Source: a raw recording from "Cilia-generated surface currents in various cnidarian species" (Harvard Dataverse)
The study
The dataset supports work on cilia-generated surface currents in cnidarians. Live animals of many groups, including corals, anemones, octocorals, hydrozoans and jellyfish, were filmed after a concentrated suspension of fluorescent beads was applied to trace any water movement along the body surface. There are usually three specimens or colonies per species, with no recorded treatments or controls.

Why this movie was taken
It is one recording of this survey, showing live Guaiagorgia anas, colony #2, a gorgonian octocoral (branches bearing retractile eight-tentacled polyps), with 63-75 µm beads. It is a single-view, magnified colour-camera video under red fluorescence lighting. Beads are bright dots, clumps or clouds, or discs when out of focus; glow enlarges them. No tissue stain is recorded and cilia are not labelled. Orientation, µm/pixel and time of bead application are unknown. The 300 frames, 0.1668 s apart, cover 29.0 to 78.9 s of a 178 s video, an excerpt chosen for a steady view; one frame in 5 was kept, dark margins were cropped and contrast is unchanged. Beads can also move by sinking, leftover flow or the animal's own movements, and can stick in mucus; whole-view shifts and focus or brightness changes can come from the camera or operator.

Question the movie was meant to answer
Do beads move relative to the colony's surface and, if so, where, in which direction and how fast?

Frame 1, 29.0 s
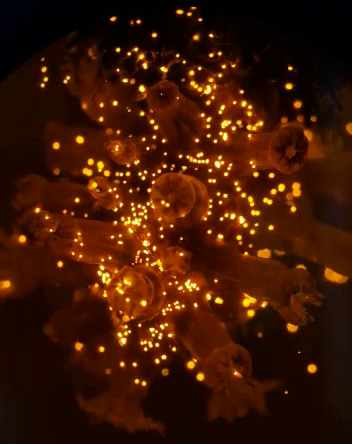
This is a branch of a gorgonian colony, whose polyps are clonal units rooted in a shared living tissue, the coenenchyme. In octocorals generally, each polyp is a hollow column held out by internal water pressure and muscle. It ends in a mouth ringed by eight tentacles, and canals through the coenenchyme link the gut cavities. A ciliated groove in the pharynx (the siphonoglyph) drives water inward. Whether cilia on the outer epithelium also move water along the body surface varies among cnidarians, and the beads test that here. Steady, directed travel relative to the tissue would support such transport, whereas beads that stay put would suggest weak flow, mucus adhesion or simple settling.

The polyps are in a mixed state. Many columns stand well extended, yet several end in rounded, radially grooved tips with no spread tentacles, so their oral ends are probably partly or wholly closed. Others carry short, crumpled tentacles, and a few are small buttons close to the branch, probably contracted. Handling or bead application could have caused this, though no cause is visible. Most beads lie in the spaces between polyp bases, with fewer on the columns and closed tips, as expected if they sank onto the branch. One frame cannot show whether any are moving.

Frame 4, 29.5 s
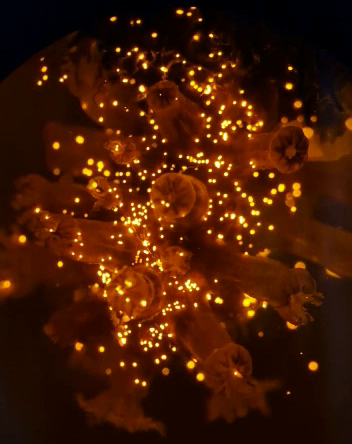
The colony holds nearly all the beads on its in-focus surface in place over this half second. Beads between the polyp bases, along the columns and on most closed oral ends keep the same arrangement, so they are probably resting on the tissue or held in mucus. A few sharp ones do shift: one in the gap below the upper-right column advances about a twentieth of a polyp-head width, and two small beads or specks over the upper-centre oral end barely move. The in-focus polyps hold their posture, with no column shortening and no closed tip opening.

Movement is clearer at the edges. A few beads beside the blurred polyp at the upper left shift slightly outward, and small particles off the lower right side move away from the branch. These are probably in open water or on loose mucus, so leftover flow fits at least as well as ciliary transport. Two large defocused discs behind the right-hand polyps become progressively hidden, and a blurred pale area nearby widens. Either those beads drift behind tissue or a background polyp is moving; this view cannot separate the two.

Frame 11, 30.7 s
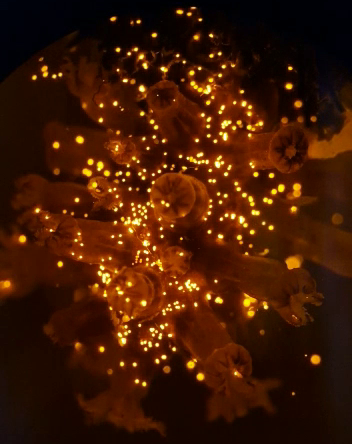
The colony still holds most beads in place, but some in-focus beads are travelling. Over 1.2 s the one in the gap below the upper-right column advances about a tenth of a polyp-head width, and two small ones over the upper-centre oral end slide the same way across it. A bead at the base of the small crumpled upper-left polyp starts moving toward that polyp's tip. They could be rolling on tissue or mucus, or drifting just above it. The in-focus polyps neither lengthen nor open, although a blurred polyp at the lower right is slowly swinging one tentacle outward.

Water around the polyps is moving too. Beside the blurred upper-left polyp, several beads travel outward by up to about a fifth of a polyp-head width, while off the lower right two small particles drift outward and a larger bead moves in a different direction. These unequal paths suggest leftover flow among suspended beads; ciliary driving is not excluded.

Behind the right-hand polyps, bright patches appear, shrink or vanish at column edges. The earlier widening patch has shrunk to a sliver, which slightly favours drifting beads or clumps partly hidden by tissue over a moving background polyp.

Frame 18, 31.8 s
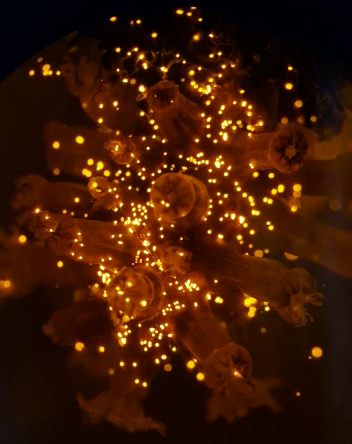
Water beneath the colony is carrying beads between the polyps. Behind the right-hand polyp, a defocused bead or clump clears the closed-looking head, appears almost round, and is then cut to a sliver along the edge of the blurred neighbouring column within about a second. A second disc emerges farther toward that polyp's base. Because both tissue edges stay put while the discs cross the gap, this strengthens the earlier reading that beads are drifting, not that a background polyp is moving.

Off the lower right, a large bead advances about a sixth of a polyp-head width while smaller particles nearby take different headings, and beads beside the upper-left polyp creep farther outward. Such mixed directions suggest shear or leftover circulation at several depths, though polyp-driven currents could contribute.

Most beads on the in-focus tissue stay put and the sharp polyps hold their posture. The few exceptions keep going: the small ones over the upper-centre oral end slide farther, the gap bead gains another tenth of a head width, and two small specks cross the blurred upper-left column toward its outer side at about that rate per second. Water or mucus close to the tissue is therefore moving in places.

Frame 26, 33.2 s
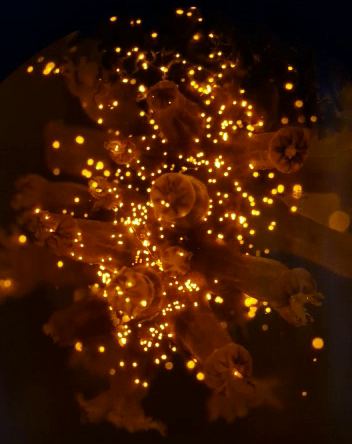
Water around the colony keeps moving while most beads on its visible tissue stay where they lie, between the polyp bases and on most columns and oral ends. The exceptions persist: the sharp bead at the small crumpled upper-left polyp now passes over that polyp's oral end, heading from base to tip at nearly a tenth of a polyp-head width per second. The sharp polyps neither extend nor open, but the blurred lower-right polyp keeps swinging a tentacle outward, probably by muscle bending, though flow could push it.

At the far edge of the blurred right-hand column, a large defocused disc emerges from a sliver to a full round over about a second. The two discs behind the nearer polyp are meanwhile lost from view. The sliver leaving one gap and the disc entering the next overlap in time, so they are probably different beads. Pale background outlines on this side also change, so the earlier preference for drift alone was too firm; background movement or reflection may contribute.

In open water, the large lower-right bead travels about a fifth of a polyp-head width, while smaller neighbours head elsewhere. A small irregular fleck slides past stationary beads near the right-hand polyps, and the upper-left beads shift and regroup. Unequal paths favour leftover circulation, although polyp-driven flow remains possible.

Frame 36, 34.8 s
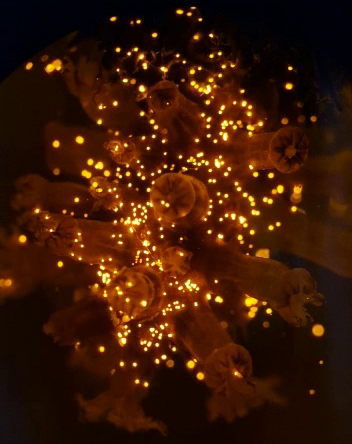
Water behind the right side of the colony is carrying beads across the polyp columns rather than along them. Behind the polyp with crumpled tentacles, a defocused bead or clump emerges past the column edge over about half a second, becoming broad and squarish, while the column stays put. Another disc rises beside stationary beads near the next polyp, and the large lower-right bead travels almost a third of a polyp-head width the same way. This shared heading modifies my earlier emphasis on mixed directions: a broad current may run at depth, although the small beads farther out still drift outward. Settling could also give larger beads a common heading, since gravity's direction is unknown.

The far disc shifts similarly but is cut off and dimmed as the pale area around it darkens, so reflection remains possible there.

Most beads on the in-focus tissue stay fixed and the sharp polyps hold their posture. Close to the tissue, however, a few beads take a different course: the sharp one crossing the small crumpled polyp continues toward its tip, now at about a tenth of a head width per second, and specks over the blurred upper-left column also run outward. Near the colony the water may thus move from its axis toward its edge; whether the polyps drive this is unproven.

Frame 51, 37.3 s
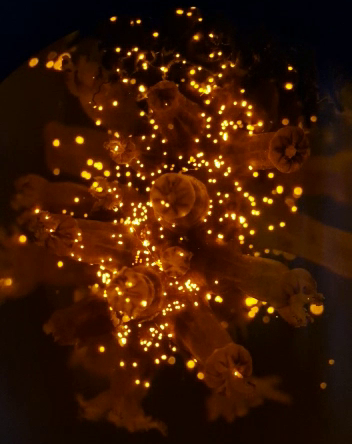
Water behind the colony is carrying beads across the polyp columns in a sustained stream. The squarish bead or clump is progressively cut off by the blurred neighbouring column and lost within about a second. At least two more discs emerge beside the polyp with crumpled tentacles, cross the same gap and are reduced to slivers by 37.3 s, while both tissue edges stay still. The large lower-right bead moves about half a polyp-head width the same way, then becomes partly hidden by the tentacles, which places it behind that polyp.

My earlier settling argument relied too heavily on bead size: these discs probably look large mainly because of defocus. The two small outer beads drift mostly sideways, so sinking alone cannot explain all the motion. Near the upper-left polyp, the outermost bead now moves partly inward, arguing against steady outward pumping that far out.

Closer in, the sharp bead clears the small crumpled polyp and heads outward at about 0.13 head widths per second. Two other moving beads, one in the right-hand gap and one on the upper-centre oral end, slow almost to rest, as if landing on tissue or mucus. The sharp polyps neither extend nor open; the blurred lower-right one now holds its swung tentacle stretched outward.

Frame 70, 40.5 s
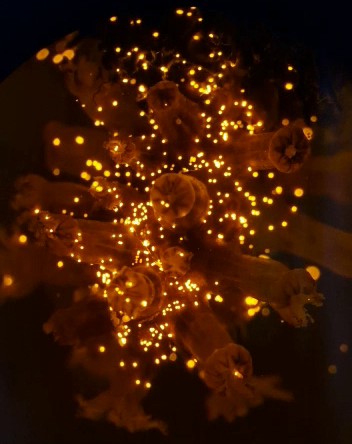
The water around the colony is now moving more coherently. The large bead passes fully behind the crumpled tentacles by about 38.3 s, reappears beyond them by 39.0 s, and covers nearly a polyp-head width in 3.2 s. Its path stays nearly straight, and the tentacles neither bend nor close, so it shows no sign of capture or deflection by the polyp. Another disc emerges beyond the same column, and a bead or clump appears beside the upper-right oral end.

The two outer lower-right beads now travel diagonally, turning from an outward course into this stream, and the upper-left group shifts the same general way and inward. A broad residual current is the simplest explanation for the stream; a ciliary contribution remains untested.

Nearer the tissue the course differs. The sharp bead that crossed the small crumpled polyp moves on outward to the edge of the blurred upper-left column, about 0.13 head widths per second, behind two smaller specks going the same way. Outward motion beside the colony that bends into a stream farther out could come from flow dividing round the branch or from cilia on the polyps. Most beads on the columns, oral ends and coenenchyme stay in place, probably settled or mucus-bound, while the polyps hold their posture.

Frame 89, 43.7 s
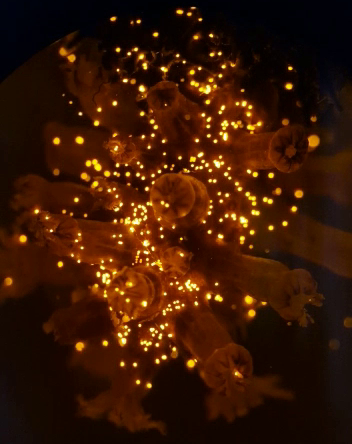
Water behind the colony keeps streaming across the polyp columns. Beyond the crumpled-tentacle polyp, the large bead slides behind the blurred column by about 42.7 s. A second disc emerges nearer that polyp's base, crosses the same gap and is gone by 43.2 s, while the tissue edges stay put. Another disc emerges from behind the upper-right oral end on a similar heading. The two outer lower-right beads now follow this heading too, moving about half a polyp-head width, so the current probably extends well beyond the polyps.

Flow differs near the upper-left polyp. The sharp bead that earlier crossed the small crumpled polyp leaves the blurred column's edge and, with two specks ahead of it, drifts out into open water, while the larger beads at the polyp's tip move inward. Outward flow beside the column thus runs alongside a stream past its tip.

A dim, defocused bead continues across the upper-centre column at about 0.06 head widths per second, a path it has followed since about 32 s; its blur suggests water in front of the column. Most sharp beads on the coenenchyme and oral ends stay put, and the polyps neither open nor contract.

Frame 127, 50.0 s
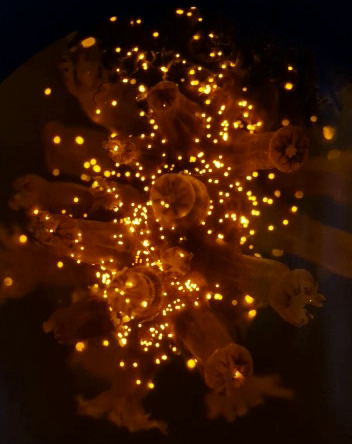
The water still carries beads past the colony as a sustained stream. A disc leaves the blurred right-hand column at 44.7 s, rises about a quarter of a polyp-head width per second and is lost behind the next blurred band; one reappearing beyond that band at 50.0 s fits the same bead. A second disc emerges beside the closed upper-right oral end and moves diagonally away, so the polyp may act as a passive obstacle, although shear would look similar. Two more emerge beyond the crumpled-tentacle column.

On the far side, the two beads by the upper-left polyp overlap into one elongated patch that slides past its tip on roughly the same heading. Meanwhile the bead that had crossed the small crumpled polyp runs outward beside the upper-left column at about 0.15 head widths per second, then turns along this stream near 49 s. Both flow dividing round the branch and polyp-driven outflow would bend a path this way.

The dim bead in front of the upper-centre column has slowed almost to a halt at that column's edge. On in-focus tissue most beads stay fixed over 6 s, but a few between the central and upper-right polyps creep about a tenth of a head width toward the central polyp. No polyp opens or retracts.

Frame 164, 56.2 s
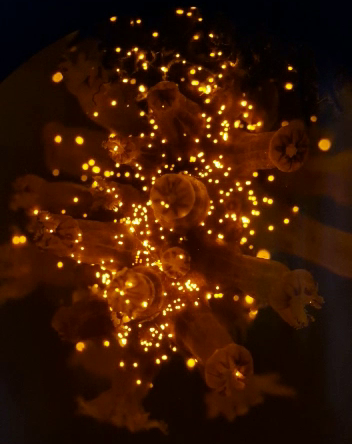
Two polyps move within about a second of each other. A small blurred knob on the lower-left polyp, perhaps a tentacle tip, is pulled in at about 53-54 s, leaving a shorter, rounder outline. At about 54-55 s the small polyp near the colony's centre draws in its one projecting edge, so its grooved oral end becomes a smooth disc. Muscle probably folds the tentacles inward, although tilting could look similar. This ends the earlier picture of the polyps holding their posture. The sharp polyps beside the small one do not follow, so no colony-wide withdrawal is evident; the two movers lie nearly three head widths apart, and chance or a shared stimulus could explain their timing.

The current persists. A disc emerges from behind the closed upper-right oral end at 52 s and moves outward at about one-sixth of a head width per second, while an upper-left bead drifts at less than half that speed. The dim bead before the upper-centre column has turned back and grown sharp, heading down the column toward the gap, so water close to the polyps recirculates there.

Beads around the moving polyp barely shift, so its folding starts no visible surface stream.

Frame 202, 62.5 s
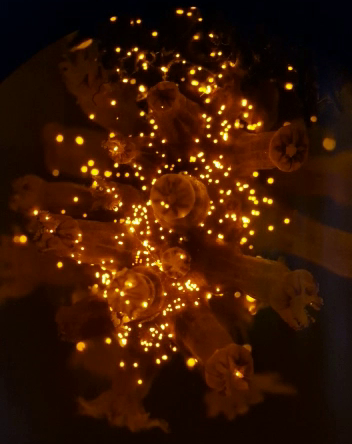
The water keeps streaming past the colony along a repeatable path. Beside the closed upper-right oral end, one disc moves diagonally outward at about a fifth of a head width per second, dimming and brightening along the way, probably as blurred tissue partly masks it. A second disc appears by 61.5 s and follows almost the same track at similar speed.

At the upper left, a disc is lost behind the blurred polyp tip by 58.4 s; what is probably the same bead or clump emerges farther along by 60.4 s, on the same general heading and now at about the right-hand speed. This revises my emphasis on slower flow there and favours a shared background current at that distance.

Nearer the tissue, the bead that turned at the upper-centre column runs back into the gap between polyps at about a tenth of a head width per second, against its earlier course and still sharp. A small speck meanwhile drifts down across the blurred upper-left column. Such looping suggests an eddy among the polyps, passive or ciliary.

The small central polyp keeps its rounded, infolded tip, so its change was not a brief twitch, and the lower-left polyp shortens a little more. One bead in the right-hand gap fades nearly in place, perhaps slowly masked.

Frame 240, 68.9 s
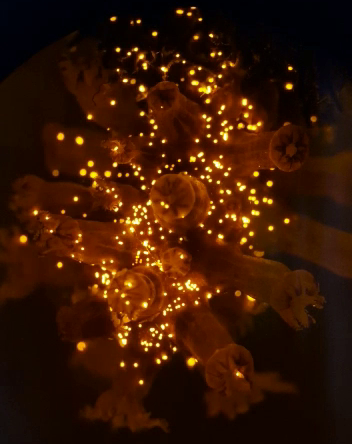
The water keeps streaming past the colony, and several beads now follow one another along the same track. As the earlier disc fades into the blurred band beyond the closed upper-right oral end, another emerges at the polyp's edge by 63.5 s. It moves diagonally outward at roughly an eighth of a head width per second, and another appears behind it by 66.7 s. Both dim or disappear near the same band, so tissue or reflection probably masks them there. Another disc leaves the lower polyp's head and travels the same general way toward the crumpled-tentacle column at similar speed. Such agreement beside separate polyps supports a shared current.

Close to the tissue the flow differs. A tiny speck crosses the upper-right column roughly against this stream from about 64 to 69 s, at 0.13 head widths per second, so a counterflow runs in front of that column; one speck cannot show whether cilia drive it. Most sharp beads on tissue stay put.

A blurred polyp at the lower left end folds in one of its two long tentacles at about 67-69 s, probably by muscle, while the other stays extended. The small central polyp's infolded edge begins to project again.

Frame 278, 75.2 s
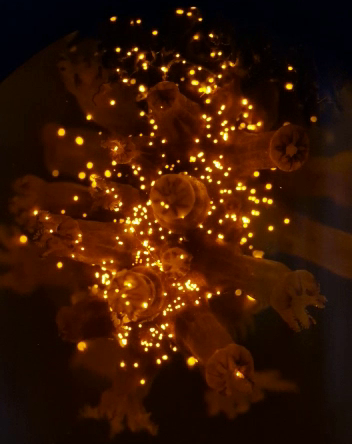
The water is still carrying beads past the colony, though less regularly than in the previous intervals. At the edge of the crumpled-tentacle polyp's column, one bead or clump is lost by about 70 s. A sliver emerges there by 71.7 s, becomes a broad double patch at 73.1 s, then loses its outer part while the inner part lingers and shrinks. The column stays put, so probably two overlapping beads separated in the stream behind it, though reflection could contribute to such quick changes. The train of discs beside the closed upper-right oral end is not evident now, suggesting the bead supply along that track is intermittent.

The blurred polyp at the lower end now draws in its longest tentacle too, starting at about 73.5 s, after the one on its other side has already folded. The inward bend does not follow the surrounding stream, so muscle is the likelier cause. The small central polyp slowly pushes its folded edge out again, nearly to its earlier reach by 74 s, then pulls it slightly back, so its infolding is reversible.

Near the upper-left column, one bead shifts slightly while its neighbour stays, so that is not whole-polyp motion. Most sharp beads on the coenenchyme and oral ends hold their places.

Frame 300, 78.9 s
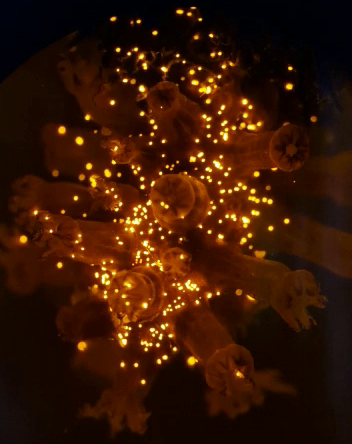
The colony ends this excerpt still holding most beads on its in-focus tissue, while a weaker-looking, patchy stream continues in the surrounding water. A tiny fleck near the closed upper-right oral end travels steadily outward at roughly a tenth of a head width per second, and a dim, defocused disc appears beside the small crumpled polyp at the upper left by 78.9 s. In the right-hand gap, a bead dims without travelling appreciably, probably because blurred tissue masks it or it sinks out of focus.

The blurred polyp at the lower end finishes drawing in its longest tentacle by about 76.5 s and keeps it folded, which favours muscle contraction over a passing push from water, although tilting remains possible. The small central polyp pulls its re-extended edge partly back.

Of the beads that can be followed through all 50 s, about two-thirds move less than a twentieth of a head width. The rest creep, a few by up to half a head width or more, with no common heading and often beside beads that stay put. This argues against a strong, uniform surface stream of these large particles, but not against local or weak ciliary transport masked by adhesion; leftover current remains the simplest explanation for the outer stream.

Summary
A gorgonian colony joins many polyps through shared living tissue, but each polyp can fold or extend by its own muscles and internal pressure. Throughout 29.0-78.9 s, many columns stood extended with closed, grooved tips, and others carried short, crumpled tentacles. A blurred lower-right polyp swung a tentacle outward at 29-39 s. At 53-55 s a lower-left polyp pulled in a knob and, about a second later, the small central polyp drew in its projecting edge, which reached out again by about 74 s. A lower polyp folded one long tentacle at 67-69 s and the other at 73-76.5 s.

Water carried beads past and behind the columns, most coherently at 37-44 s. Similar paths persisted beside the closed upper-right polyp until about 68 s, then thinned. Nearer the polyps, some beads ran from the colony's axis outward, and one looped back. Most sharp beads between polyp bases and on oral ends stayed put, but about a third crept.

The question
Partly answered. Beads do move relative to the colony. The clearest stream is in surrounding water: by 40.5 s the large lower-right bead had covered almost a head width in 3.2 s, and others moved outward beside the upper-right polyp at roughly 0.1-0.2 head widths per second. Close to the tissue, one sharp bead crossed the small crumpled polyp from base to tip and ran outward at 0.07-0.15 head widths per second before turning into the stream near 49 s. On the tissue, about two-thirds of the beads followed throughout moved less than 0.05 head widths in 50 s; a few crept 0.2-0.6, without a shared direction. Two other colonies show a similar mix of resting and creeping beads. Residual flow explains the stream most simply. Adhesion, bead size, missing scale and unknown depth, with no cilia-arrested control, prevent excluding ciliary transport.

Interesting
First, two polyps nearly three head widths apart folded within about a second, while sharp neighbours did not (53-55 s). This could be local behaviour coinciding by chance, or a selective response to one stimulus. I am fairly confident of the timing, but not of its cause. Touching single polyps while filming many, with and without nerve or muscle blockers, would test it.

Second, a bead drifted up the upper-centre column out of focus from about 32 s, turned at about 50 s, and came back sharp into the gap by 67 s. This looks like an eddy among the polyps. Cilia make vortices close to the tissue of a stony coral (PMC7200650), but recirculation also forms passively behind gorgonian colonies (PMC10038146). Confidence in the path is high, in a ciliary cause low. Repeating this in still water with a ciliary inhibitor and smaller beads would separate them.

Third, a bead stayed in the grooved oral end of the lower polyp throughout, neither visibly swallowed nor cleared. The closed polyp may not have been handling particles, or mucus may have held the bead. I am confident it stayed, but unsure why. Offering beads and food to open and closed polyps would test this.

